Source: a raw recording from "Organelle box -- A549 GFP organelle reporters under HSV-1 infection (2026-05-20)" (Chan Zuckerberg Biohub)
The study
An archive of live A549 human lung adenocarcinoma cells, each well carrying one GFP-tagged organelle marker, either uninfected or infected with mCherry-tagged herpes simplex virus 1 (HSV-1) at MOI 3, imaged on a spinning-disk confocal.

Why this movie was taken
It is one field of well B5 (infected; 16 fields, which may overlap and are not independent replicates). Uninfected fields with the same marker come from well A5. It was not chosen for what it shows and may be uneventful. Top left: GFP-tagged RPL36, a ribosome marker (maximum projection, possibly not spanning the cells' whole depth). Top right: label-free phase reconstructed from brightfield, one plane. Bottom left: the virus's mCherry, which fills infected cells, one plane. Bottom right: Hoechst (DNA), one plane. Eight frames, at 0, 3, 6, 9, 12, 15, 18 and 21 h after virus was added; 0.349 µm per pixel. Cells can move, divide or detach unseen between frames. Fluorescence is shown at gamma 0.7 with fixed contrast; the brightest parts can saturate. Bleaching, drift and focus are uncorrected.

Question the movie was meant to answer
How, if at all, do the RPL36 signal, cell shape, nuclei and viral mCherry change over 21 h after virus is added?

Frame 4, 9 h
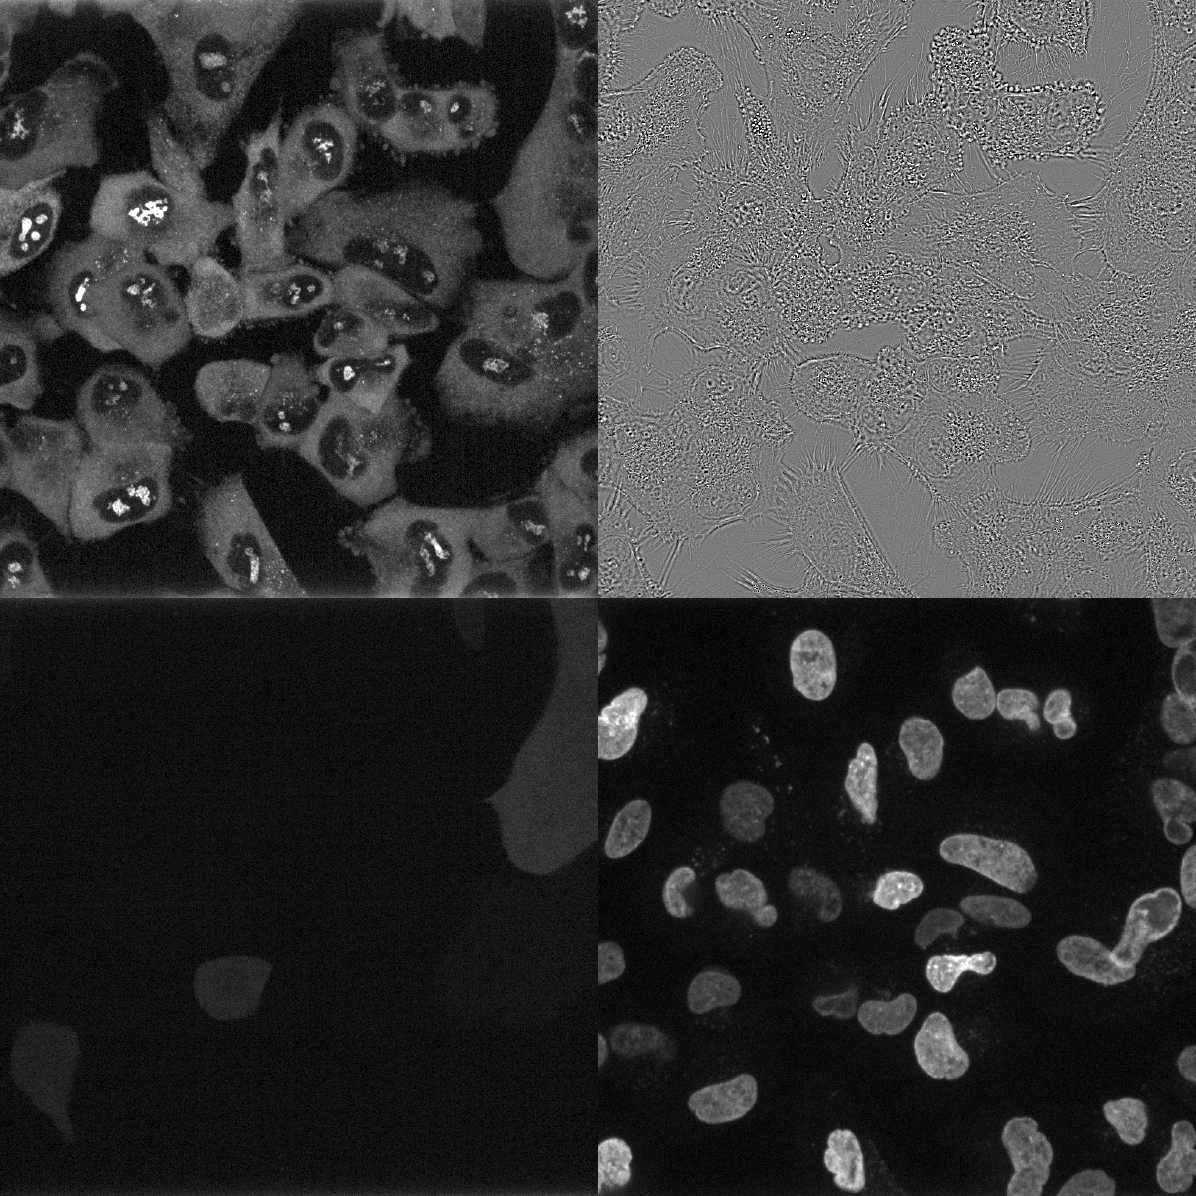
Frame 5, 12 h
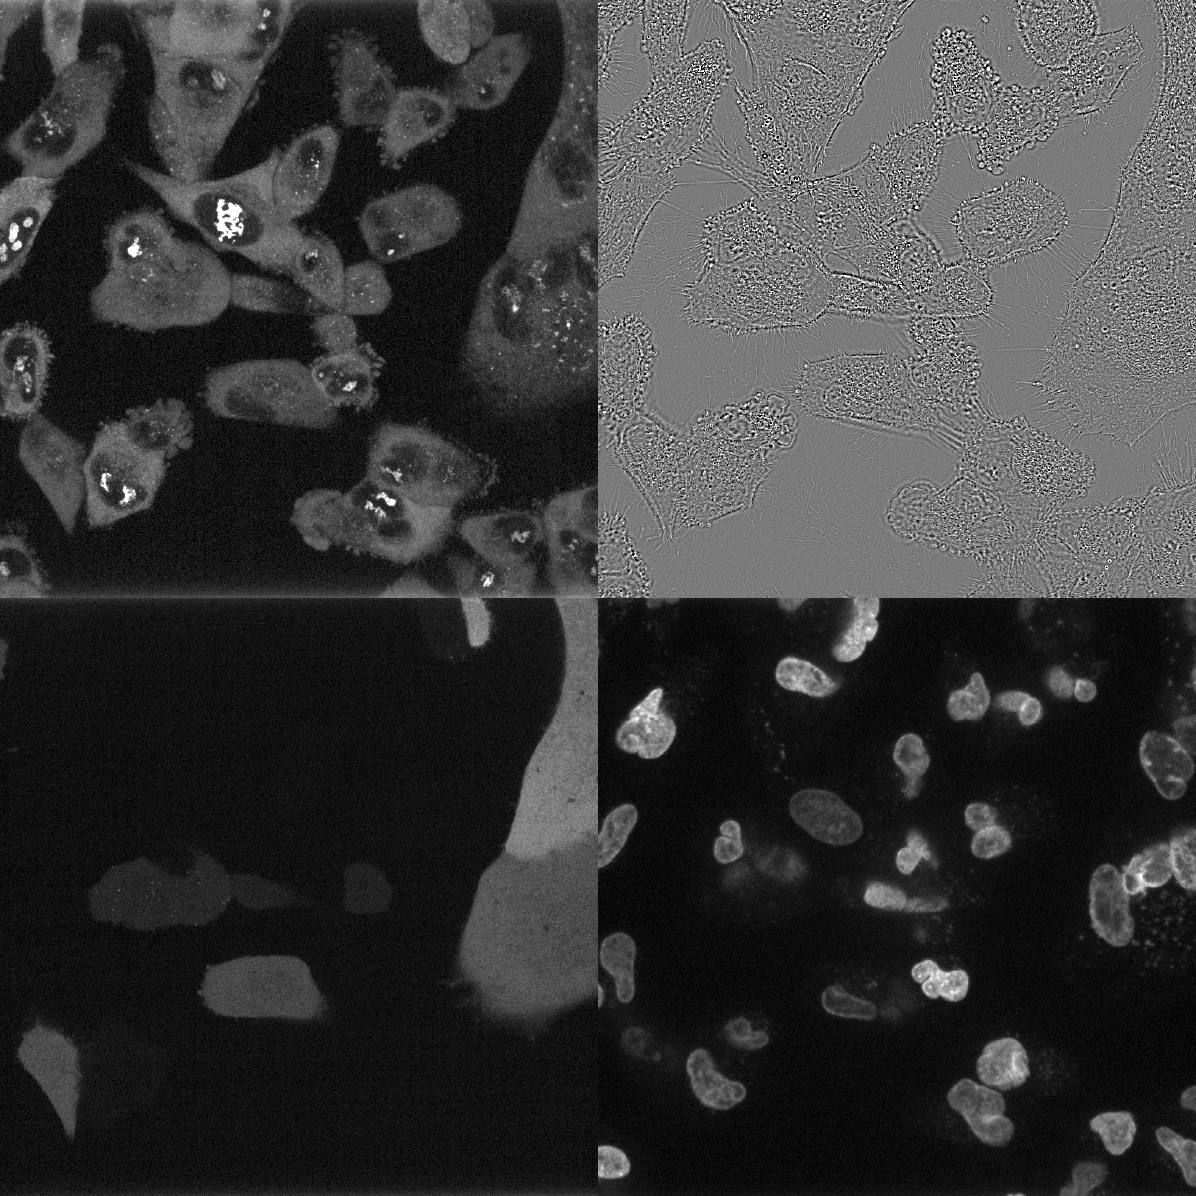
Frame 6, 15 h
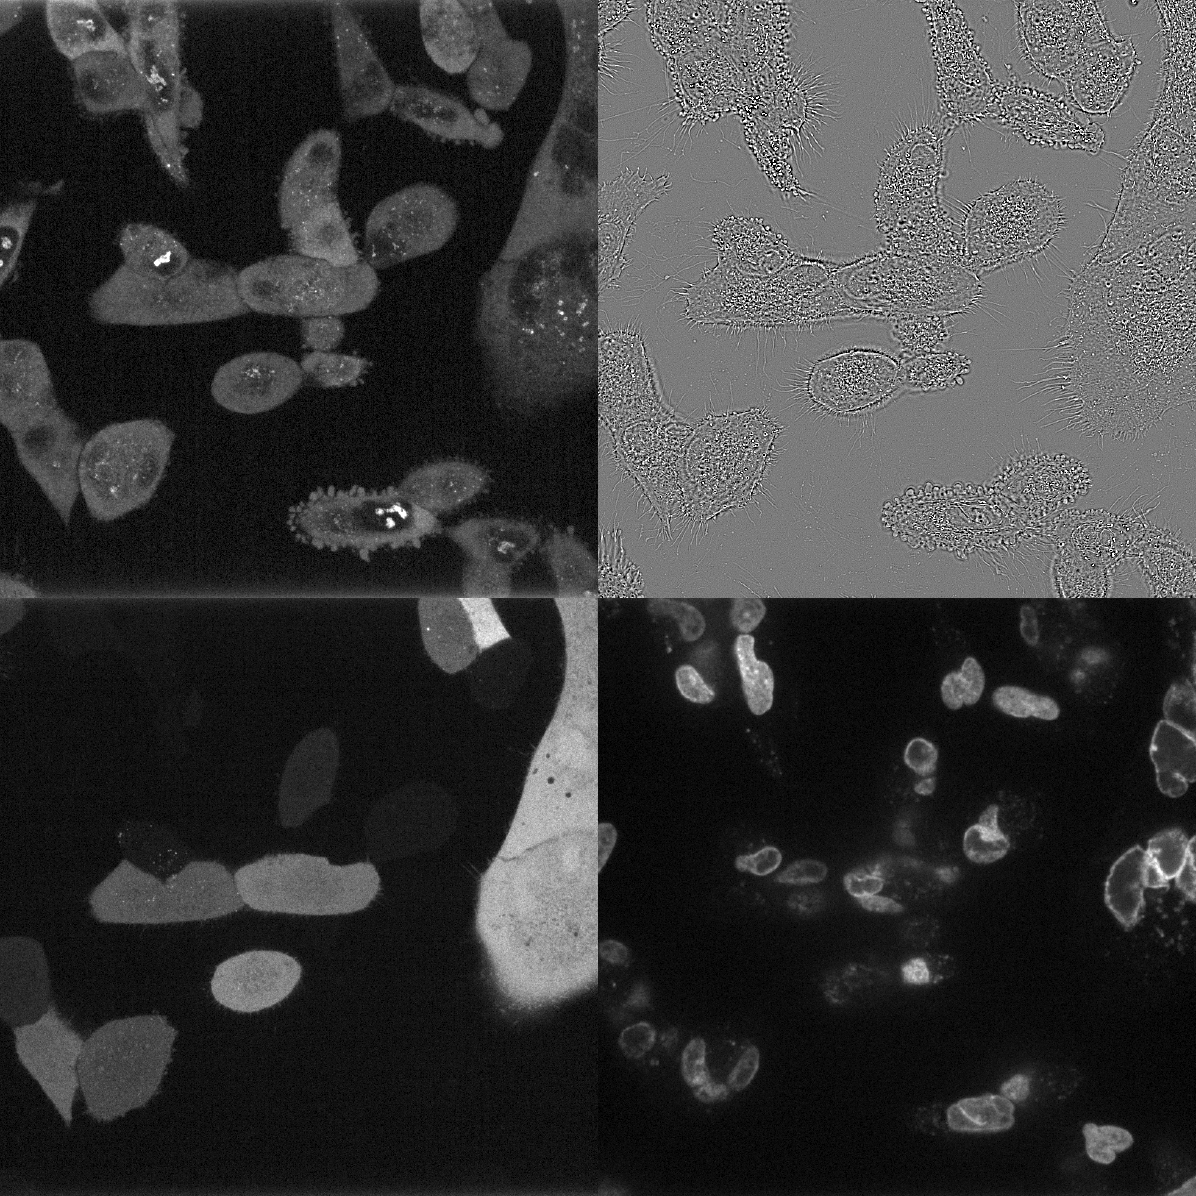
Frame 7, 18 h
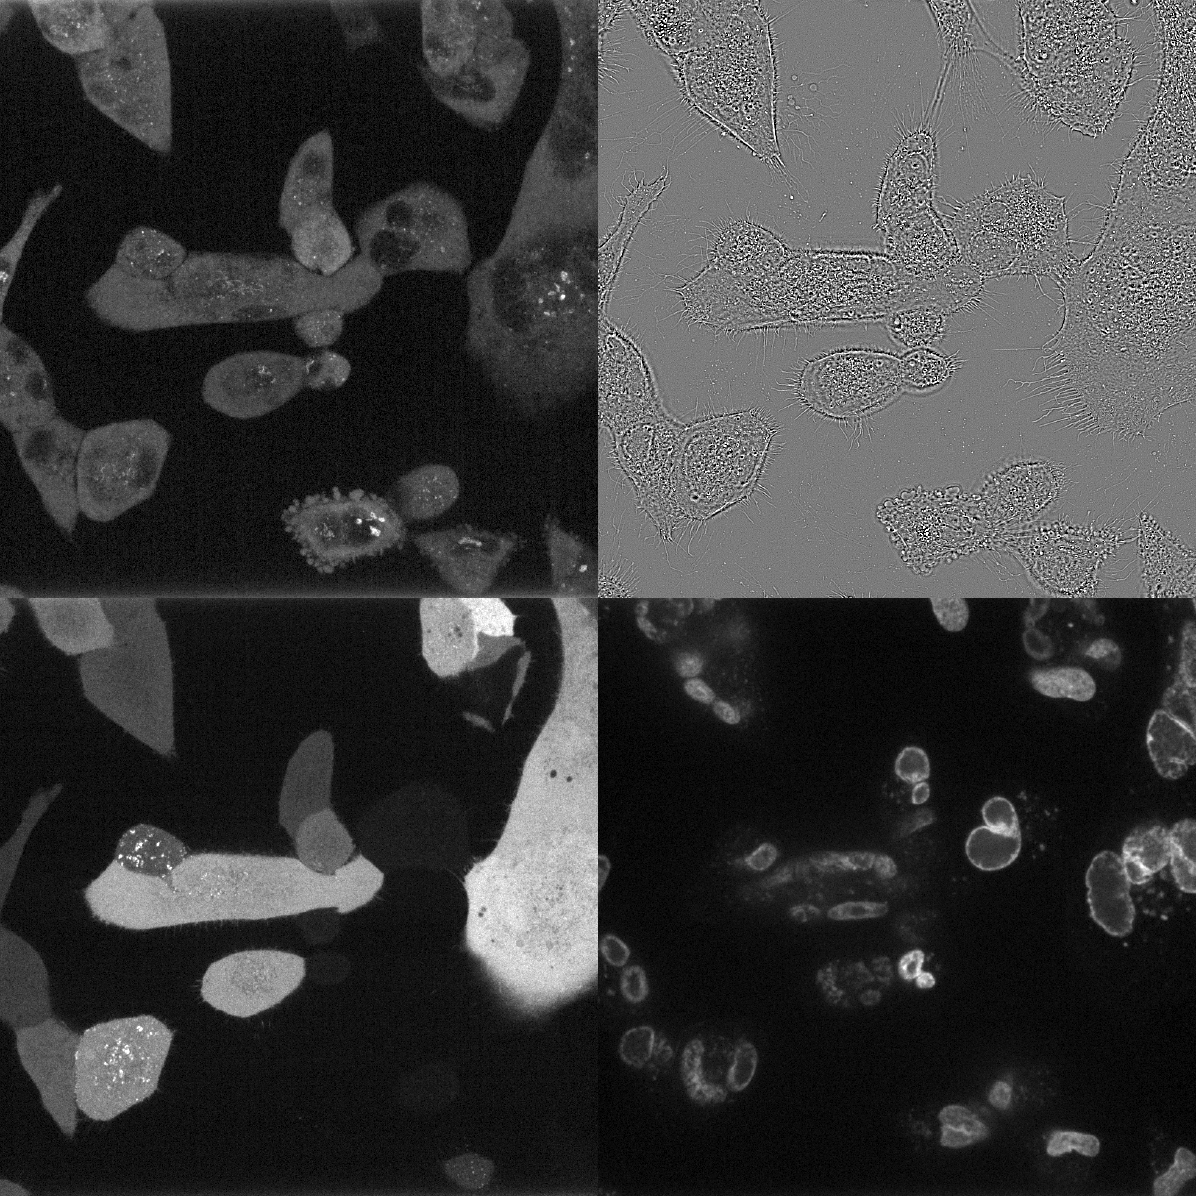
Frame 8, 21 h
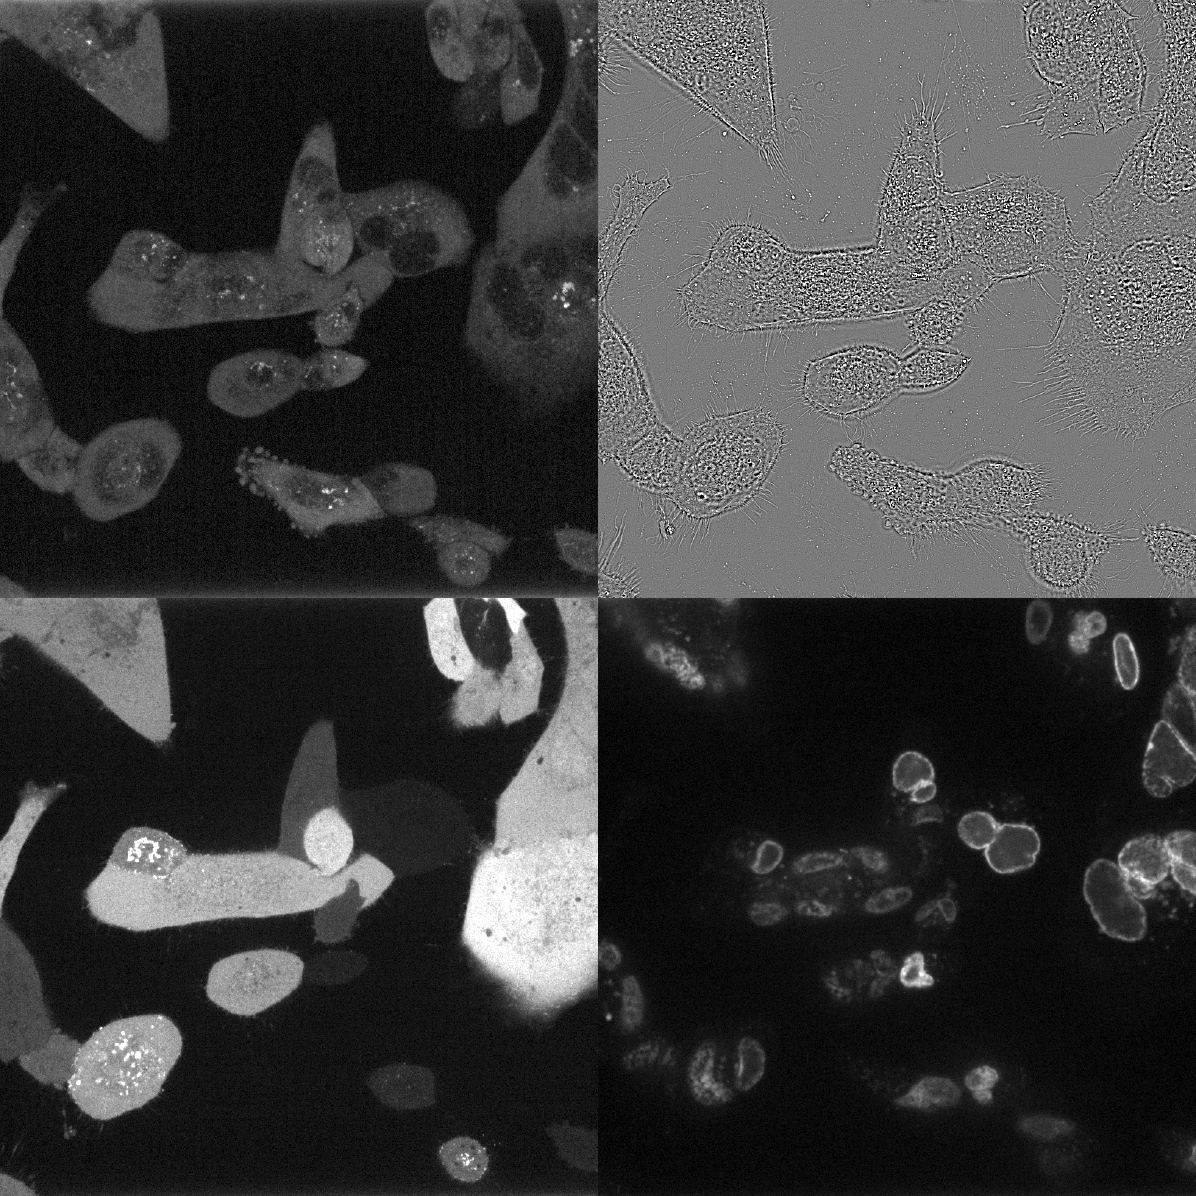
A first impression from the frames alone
Blebbing precedes detectable mCherry and subsides as it rises: damage-like shape inversely related to reporter. Seen: at 9-15 h the most beaded or blebbed cells have little or no mCherry, while strong positives have smooth or straight edges. The upper-left cells become smoother as they turn positive by 18 h, and one negative cell stays blebbed through 18 h. Established: blebs need cortical contractility or weak membrane-cortex attachment, and HSV-1 remodels actin. Inference: a contractile phase before reporter expression may be switched off by later viral gene products, so blebbing would mark a stage of infection rather than death. Alternatively, blebbed cells are uninfected or abortively infected and stressed by their neighbours.

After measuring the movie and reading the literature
Many infected cells bleb, glow, then smooth out
In one well of lung cells given herpes simplex virus, 8 of 11 hand-followed cells that later glowed red were fringed with small surface bubbles while the red signal was still undetectable, and 7 of those 8 were smooth by the end, though the cause was not tested.

What is missing comes first. Cells were hand-picked and scored unblinded, from one infected well imaged every 3 h. No viral-protein, actin or myosin signal exists, so cause and mechanism are untested.

Cells in this well retract from their monolayer at about 6-12 h, and many carry a fringe of small round blebs. The beads appear in the GFP projection and independently in single-plane phase, so projection alone did not create them.

The first reader's contrast is visible: the most blebbed cells have background or faint mCherry, and bright cells mostly have smooth edges. Of 15 tracked cells, 11 were seen both at background and later positive. Eight of the 11 were clearly blebbed while at background; five of the eight were smooth at the first detectable frame and seven by the end (phase). Pooled edge roughness was lower on positive than negative edges in all four fields (0.08-0.16 against 0.24-0.32).

Evidence against a strict rule is real. M6 and P2b2 had no clear blebbed phase while negative. P15b stayed beaded while strongly positive. M7, P2a and P1c kept some blebs into weak expression. M2 stayed blebbed and negative to 21 h. At a stricter roughness cut some single frames tied or reversed; a cruder protrusion measure peaked in faintly positive rather than negative cells; and uninfected ragged edges score higher than infected ones, so the index is not specific to blebs. The permutation p treats segments of one cell as independent. Uninfected fields show no blebbing wave, but one beaded cell occurs in A5_3 and few free edges remain later.

What follows: in these tracked cells blebbing was usually reversible and followed by reporter signal, which argues against terminal death or purely uninfected bystanders. That it is a stage of infection is inference. Retraction and respreading, or fusion into smooth syncytia (likely in part for M8, unlikely for M1, M4 and P1a), could explain some of it. Because mCherry is a single plane with a black point and unknown promoter, viral genes may already be on in 'negative' cells.

The record reports nothing. The nearest paper opened puts HSV-1 blebbing late in fibroblasts; early blebbing then respreading is established for vaccinia. What remains new is the bleb-then-smooth order around reporter detection in HSV-1-infected A549 cells: a new case of a known kind, needing blinded, faster imaging with an early viral marker and ROCK or late-gene blocks.

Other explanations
1. Loss of adhesion, retraction and respreading, with reporter timing only coincident (about 25% as the whole account). For: the monolayer retracts at 6-12 h. Against: the pooled contrast persists after matching field and time, although single frames vary.
2. Fusion: a smooth positive syncytium absorbs blebbed negative cells, giving mCherry and smooth edge together (about 10% as the whole account). For: M8 merges into a larger smooth area. Against: M1, M4 and P1a keep their own outline and faint graded signal.
3. Apoptosis or abortive infection. Possible for M2; unlikely for the 7 cells that smoothed and stayed attached. No death marker exists here.
4. Uninfected bystander stress. Unlikely to explain the 8 that turned positive within 3-6 h, though later infection by spread is not excluded; open for M2. A beaded uninfected cell in A5_3 shows blebs are not specific to infection.
5. Imaging artefact. GFP projection can stack blebs from different heights onto the outline; bleaching can hide them. Single-plane phase shows the change too, so projection alone is unlikely. Single-plane mCherry, gamma and a black point can hide weak expression, so the order relative to true expression could be an artefact.

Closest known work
Nearest: PMC7948757 (passages opened): live HSV-1 eYFP-ICP0/gC-mCherry in HFF cells. Same: infection-stage reporter, blebbing and thin protrusions. Differs: blebbing is placed at stage 4, late, with gC at the plasma membrane, and read as possibly cytotoxic.
PMC5425256 (passages opened): vaccinia F11 drives RhoC-ROCK contraction and blebbing peaking about 3 h 40 min, then respreading. Same order, different virus; mechanism shown there only.
PMC6249643 (passages opened): label-free HSV-1-GFP in HeLa shows CPE from 8-10 h and surface roughening at 16 h; quantified blebbing is for vaccinia.
PMC3185536 (passages opened): review of HSV apoptosis and its prevention; the bleb passage concerns a pro-apoptotic mutant.
PMC10374626 (passages opened): HSV-1 cell-state progression; no bleb passage among those returned.
PMC13431605 (abstract opening only, not opened): HSV-1 US3 remodels F-actin; a lead, not a test.
Left as new: in A549 with HSV-1, individual cells blebbed while the reporter is undetectable and smooth afterwards. Only passages were read and only openly licensed papers searched, so an older report may exist.

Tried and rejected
Mask-minus-opening protrusion area: confounded by corners, clefts and ragged lamellae; its results did not support a simple fall from negative to positive (highest in the faint bin; reversed in B5_2 at 12 h). Blob counting: missed the obviously blebbed lower-edge cell, failing its positive control. Contour sinuosity (cut 1.35): includes scan-edge segments and some frames tie or reverse; a check removed those segments in infected fields and used a 1.25 cut chosen after seeing a check, with no permutation at 1.35. First per-cell mCherry numbers had a 20-pixel title-bar offset and were replaced by a check.

